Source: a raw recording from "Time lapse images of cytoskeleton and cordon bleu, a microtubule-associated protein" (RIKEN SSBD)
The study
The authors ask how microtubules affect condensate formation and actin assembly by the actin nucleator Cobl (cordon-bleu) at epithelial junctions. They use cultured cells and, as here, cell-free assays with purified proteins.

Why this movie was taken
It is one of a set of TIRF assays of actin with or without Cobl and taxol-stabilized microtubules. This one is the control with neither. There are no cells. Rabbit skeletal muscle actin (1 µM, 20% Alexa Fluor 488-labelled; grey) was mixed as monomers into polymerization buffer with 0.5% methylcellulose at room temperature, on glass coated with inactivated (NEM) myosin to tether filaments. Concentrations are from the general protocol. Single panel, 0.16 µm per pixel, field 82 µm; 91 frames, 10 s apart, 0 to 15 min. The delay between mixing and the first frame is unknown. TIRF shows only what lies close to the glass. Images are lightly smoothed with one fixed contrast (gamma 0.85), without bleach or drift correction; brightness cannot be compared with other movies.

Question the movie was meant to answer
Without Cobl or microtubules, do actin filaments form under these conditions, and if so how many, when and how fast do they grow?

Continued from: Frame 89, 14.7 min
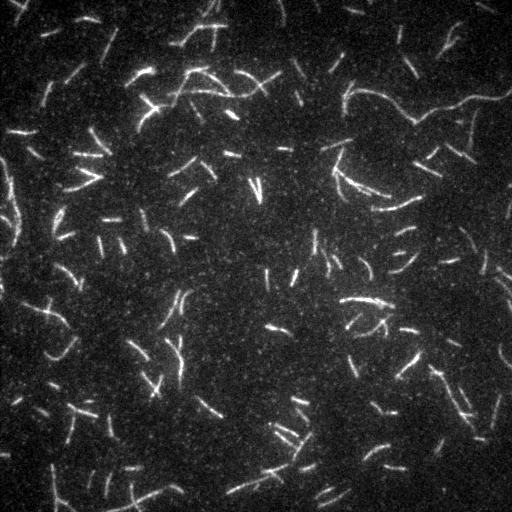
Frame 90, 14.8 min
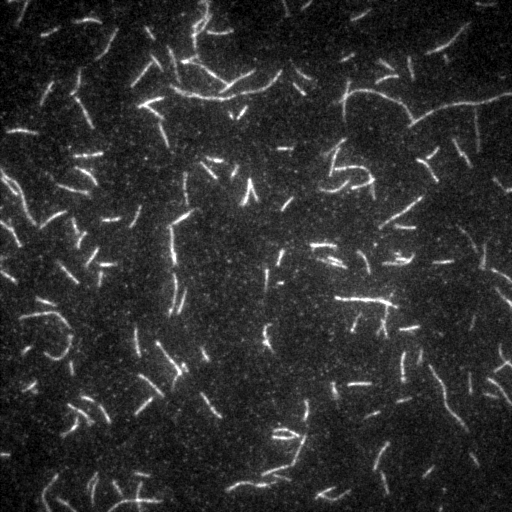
Actin filaments keep swapping partners by thermal motion, with no measurable lengthening of followed filaments over these 10 s. At the lower edge, the apparent 4 µm gain has vanished, confirming that a neighbour had only touched its end. At lower centre, an 11 µm line has separated into two pieces, one of which now lines up with a different filament, so that line was at least partly a chain. Left of centre, several short filaments newly form a vertical chain, but a kink and a gap again favour touching.

The 31 µm join between the upper-right and right-edge filaments persists, yet its V has sharpened and one tip now slightly overshoots the other. The joint flexes more sharply than a continuous filament usually would, which favours contact over annealing there.

The upper of the two 10 µm filaments right of centre seems to have curled into a hook, although neighbours could make this shape. The long (19–20 µm) and lower-right (12 µm) filaments keep their lengths, the latter now clear of its side arms, and about 125 filaments are visible.

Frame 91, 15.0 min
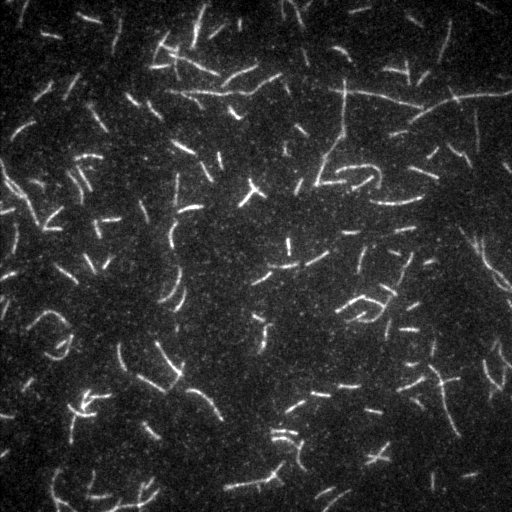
Actin ends the recording as a crowded surface layer that is still filling. Over these last 10 s single filaments do not lengthen measurably, but about 130 are now in view, roughly half as many again as at 11 min, and their summed length has nearly doubled since then, from about 370 to 690 µm. The 31 µm join has failed: the upper-right filament (about 15 µm) now ends against the flank of the right-edge one, roughly 3 µm from that filament's tip, so the two touched without annealing.

Thermal motion also opened gaps in the vertical chain left of centre and turned the central V into a Y, as two sliding filaments would. Right of centre, a new kinked line of about 18 µm probably links neighbours already there. The upper 10 µm filament's hook persists after a neighbour separates, supporting one curled filament. Its lower partner seems to have buckled sharply, so I probably overstated its pinning.

The long (19 µm) and lower-right (12 µm) filaments keep their lengths, but over the last four minutes the lower-left arc and the left filament each gained 0.3–0.4 µm per minute, so some ends still elongate. Actin alone thus went from one visible filament to about 130 in 15 minutes. Capture, and possibly carried-over fragments, contribute to that rise, so it is not a nucleation rate.

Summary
Purified actin assembled without cells, Cobl or microtubules. Spontaneous nucleation is slow because dimers and trimers usually fall apart; surviving nuclei elongate by monomer addition. NEM-myosin and methylcellulose then bring filaments to the glass and hold them there loosely. At 0 min, one filament of about 3.5 µm lay at the surface, amid haze and specks that were probably mostly unassembled actin. Filaments then accumulated: about 5 at 2 min, 12 at 4, 30 at 6, 50 at 8, 75 at 10, 100 at 13 and 130 at 15. Many appeared already several micrometres long within 10–20 s, so they were captured from solution, where they had grown, annealed or been carried over as fragments. Some also lengthened at the glass, by 0.4–0.9 µm per minute between 2 and 8 min and by 0.3–0.4 after 11 min. There was no plateau: between 11 and 15 min the summed length of visible filament nearly doubled, from about 370 to 690 µm. Thermal motion kept swivelling, bending and rearranging filaments, making and breaking contacts. A typical isolated filament was about 2 µm at 6 min and 3.5 µm from 10 min on, alongside a few of 10–19 µm.

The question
Partly answered. Actin does form filaments without Cobl or microtubules: from 1 visible at 0 min to about 75 at 10 min and 130 at 15 min, or roughly 1.9 per 100 µm² at the end, and the number was still rising. The 0, 10 and 15 min frames show the rise most simply. Growing filaments gained at most about 0.9 µm per minute, below the roughly 1.5 expected, and others barely grew.

The movie cannot give a nucleation rate or true lag time, because capture adds filaments, some may be carried-over fragments, the mixing delay is unknown, and overlaps make counts approximate. The two other controls also accumulate filaments but reach visibly different densities, so one replicate is a weak baseline. It also cannot show what Cobl or microtubules change.

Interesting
1. Elongation was slow and uneven. The far-right filament stayed near 5 µm from about 4 min, and the upper-right one near 15 µm after 10.5 min, while the lower-left arc and the left filament still gained 0.3–0.4 µm per minute between 11 and 15 min. NEM-myosin itself is an unlikely cause, since in other TIRF assays barbed ends grow at the usual rate on it (PMC4375888). Capped ends or poorly competent monomer could explain it; monomer depletion alone would not stop some ends and spare others. The unevenness is fairly certain, its cause is not. Gel-filtered actin, several concentrations and pelleting at 15 min would separate these.

2. End-to-end annealing probably lengthens some filaments. Near 10.5 min, 11.5 and 3 µm pieces became one 15 µm line within 10 s, which flexed as one for over four minutes. Near 13 min a right-edge filament likewise took up a 3 µm neighbour and stayed longer, though it may have slid in from outside the field. I am moderately confident, since many other joins broke, including a 31 µm one by 15 min. Mixing filaments pre-grown in two colours and imaging faster would test it.

3. Actin alone makes transient forks, crosses and thick rods. They imitate branches and bundles, but most of those followed came apart, often within 10–20 s. Crowding by methylcellulose probably promotes them; other polymeric crowders are known to bundle actin (PMC10216264). I am confident in their reversibility, less so in the cause. Varying methylcellulose and measuring contact lifetimes with and without Cobl would test whether Cobl stabilises contacts.

